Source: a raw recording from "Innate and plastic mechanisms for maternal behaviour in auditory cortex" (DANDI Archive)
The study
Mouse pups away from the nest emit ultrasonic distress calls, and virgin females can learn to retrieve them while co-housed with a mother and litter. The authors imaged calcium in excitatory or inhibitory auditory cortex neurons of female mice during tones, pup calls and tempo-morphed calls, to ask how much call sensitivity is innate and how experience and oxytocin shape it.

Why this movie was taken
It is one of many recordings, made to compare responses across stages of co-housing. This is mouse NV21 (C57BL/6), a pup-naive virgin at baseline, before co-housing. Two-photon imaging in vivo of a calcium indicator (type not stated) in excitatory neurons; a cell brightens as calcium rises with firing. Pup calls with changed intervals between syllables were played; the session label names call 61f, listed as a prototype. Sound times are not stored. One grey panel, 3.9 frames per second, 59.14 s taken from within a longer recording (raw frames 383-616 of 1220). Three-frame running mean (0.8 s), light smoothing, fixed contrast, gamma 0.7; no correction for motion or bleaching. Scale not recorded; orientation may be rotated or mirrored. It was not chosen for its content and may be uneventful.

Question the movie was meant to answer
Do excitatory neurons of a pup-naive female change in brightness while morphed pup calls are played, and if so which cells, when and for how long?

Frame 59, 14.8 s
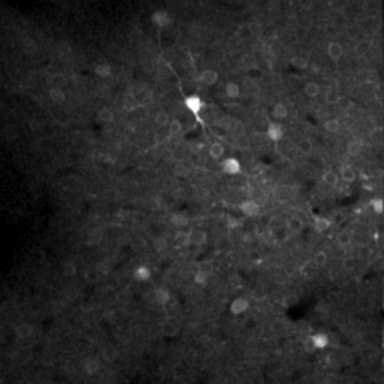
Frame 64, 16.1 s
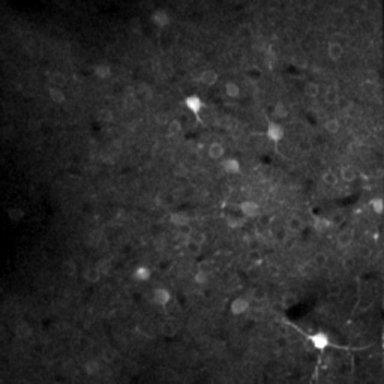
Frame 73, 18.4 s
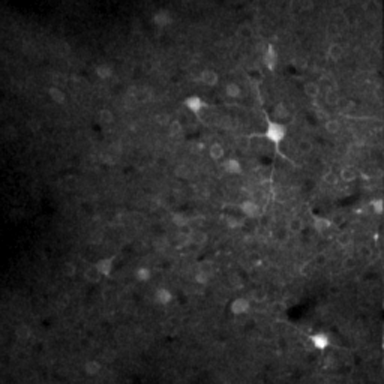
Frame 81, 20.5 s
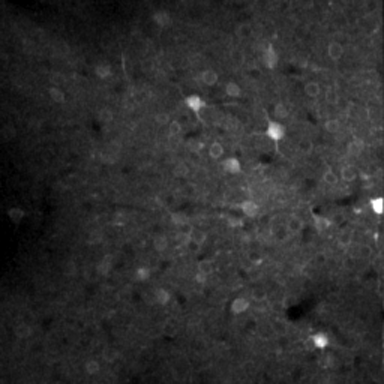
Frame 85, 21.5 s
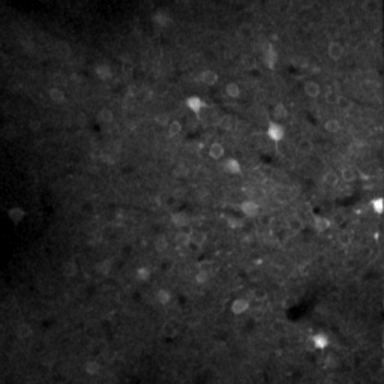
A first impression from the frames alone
Different dendrites of one neuron carry calcium in different bursts: one set in solo bursts, another branch in paired bursts. Frames: in the solo burst at 14.8-15.1 s the ascending and descending branches are bright and the thick sideways branch is not evident, although the soma signal is very strong. In the two bursts paired with the right-hand neuron (34.3-37 s and 42.2-44 s) the sideways branch is the brightest process. Near 41.0 s the lower branch shows during a modest rise. By 42.2 s, with no obvious tissue movement, the sideways branch dominates and the lower branch is dim. Established knowledge: back-propagation can fail at branch points, and local dendritic spikes can confine calcium to one branch. Inference: this cell may be driven through different branches in different network events, with the sideways branch used when its neighbour also fires. Main rivals: the 28-32 s tissue shift brought the sideways branch into focus, or that branch belongs to a third cell.

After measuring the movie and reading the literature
Sideways dendrite probably belongs to a hidden second neuron
A dendrite that seemed to switch on in only some bursts of one mouse auditory cortex neuron more likely belongs to a second, overlapping neuron, because it stayed dark in nine of that neuron's ten clear bursts and once lit up without it, although the second cell's body was never clearly seen.

What could not be tested comes first: no z-stack exists, so which cell owns the sideways process is inferred. Nothing below reaches beyond one pair of overlapping structures in one mouse.

The pixels bear out the first reader. In the burst near 14.8 s the left-hand neuron's soma, stem, ascending and thin basal branches brighten while the process pointing right stays at noise. Near 34 s and 42 s that process is bright (+2,751 and +2,536). One correction: at 34 s the other branches also light, and at 42 s a small stem rise follows.

The reading that one neuron carries calcium in different branches is not supported. Across the main movie and a second recording of the same cells (rec_15980753), the sideways process stays dark in 9 of 10 of the neuron's bursts. In 1 of 3 sideways events it lights with no rise in the neuron at all, and at 42 s the soma region brightens with almost none of the neuron's own dendritic pattern. The signal is brightest in a blob at the soma's right edge and tapers away; factorisation separates it from the neuron and its known dendrites. As a control, the right-hand neuron's left and lower dendrites light in 7 of 7 of its large bursts.

I put a second, overlapping neuron at about 85%. Several results hold this down. Its body is never resolved; in rec_15980753 the hidden-body residual is near noise. The rim left of the soma is hardly brighter than in one of the neuron's own bursts. Two of three sideways events come with some activity in the first neuron. Thin branches can also vanish in weak bursts. A local dendritic spike stays possible (about 9%). In a later recording, 2 of 13 bursts had small side rises after drift. Focus shift is rejected.

The proposed rule also fails: at frame 100 of rec_15980753 both neurons burst and the process stays dark. All 3 sideways events fall on right-hand bursts, but 4 of 7 large right-hand bursts have none, and sound times are not stored.

Could the data handling produce this? Projection of depth into one optical plane is the explanation itself. The 0.8 s running mean hides order but cannot make the 9-of-10 dissociation. The clips are 234 raw frames each from 1,220 and 820, so rates are untested.

The source paper could not be opened. The pitfall is well known: PMC8815790 shows false transients from overlapping sources, and PMC6974354 warns that they can mimic local dendritic events. Nothing new in kind remains.

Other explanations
1. Local dendritic spike in one dendrite of A (about 9%). For: A's soma region rises at frames 167-169 without the stem; 2 of 3 sideways events have some A rise; B's soma is unresolved. Against: the root beside the soma is dark in 9 of 10 A bursts, one saturating, so back-propagation would have to fail at the first few pixels each time. Not separable for certain without a z-stack.
2. A process of the right-hand neuron (about 4%). For: 3 of 3 sideways events coincide with its bursts, and the process points at its ascending dendrite; a sub-threshold side rise (2.9 SD, frame 70 of rec_15980753) also falls at a smaller burst of it. Against: 4 of its 7 large bursts leave the process dark (main 75, 112; rec_15980753 100, 140), and it tapers away from A. A +351 side rise near frame 75 is below the event threshold.
3. Focus or tissue shift at 28-32 s (about 1%). For: both main-movie events follow it. Against: the process is faintly visible before it, a small A burst at frames 160-161 leaves it dark, and rec_15980753 shows both states with drift of at most 0.2 px at frames 160-180.
4. Saturation, display scaling or bleaching (about 1%). Side and stem ROIs never saturate; the soma and shoulder do, so their peak ratios are not used.

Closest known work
Nearest opened: PMC8815790 (TUnCaT; passages). Same: false transients come from neighbouring cells, dendrites or background, are recognised because the spatial profile does not match the neuron, and are removed with NMF. Differs: somatic traces, not an apparent branch-specific signal. Nothing is left as new in kind; only this one example.
PMC6974354 (opened, passages): in mouse V1 layer 5 cells sibling apical tuft branches correlate at r 0.92, branch-specific activity is rare and limited to the smallest events, and contamination from other labelled cells may look like local signals. Same: it states this pitfall. Differs: apical tufts, sparse labelling, V1.
PMC10515957 and PMC5661356: abstracts only; demixing of overlapping cells.
PMC9233502: abstract only; tuft and basal dendrites of layer 2/3 auditory cortex neurons differ after learning.
PMC8387235: opened; related behaviour, no overlap in the passages read.

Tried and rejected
- Timing ('sideways leads'): withdrawn; not resolved with the 0.8 s running mean.
- Left halo as direct evidence of B's soma: dropped. In rec_15980753 and rec_15980754 it fluctuates separately (residual r with the sideways process 0.05 and 0.20), and 0.32 in main; the rim in main barely exceeds A's own burst.
- Residual after subtracting A's footprint: positive in A's soma region in main (+3,883 and +2,297) but not convincing in rec_15980753 (+600); so support for a hidden body is 2 of 3 events.
- Soma-to-branch ratios at peak: rejected because the soma saturates (15 frames in main, 137 in rec_15980753).
- Focus change: tested and rejected.

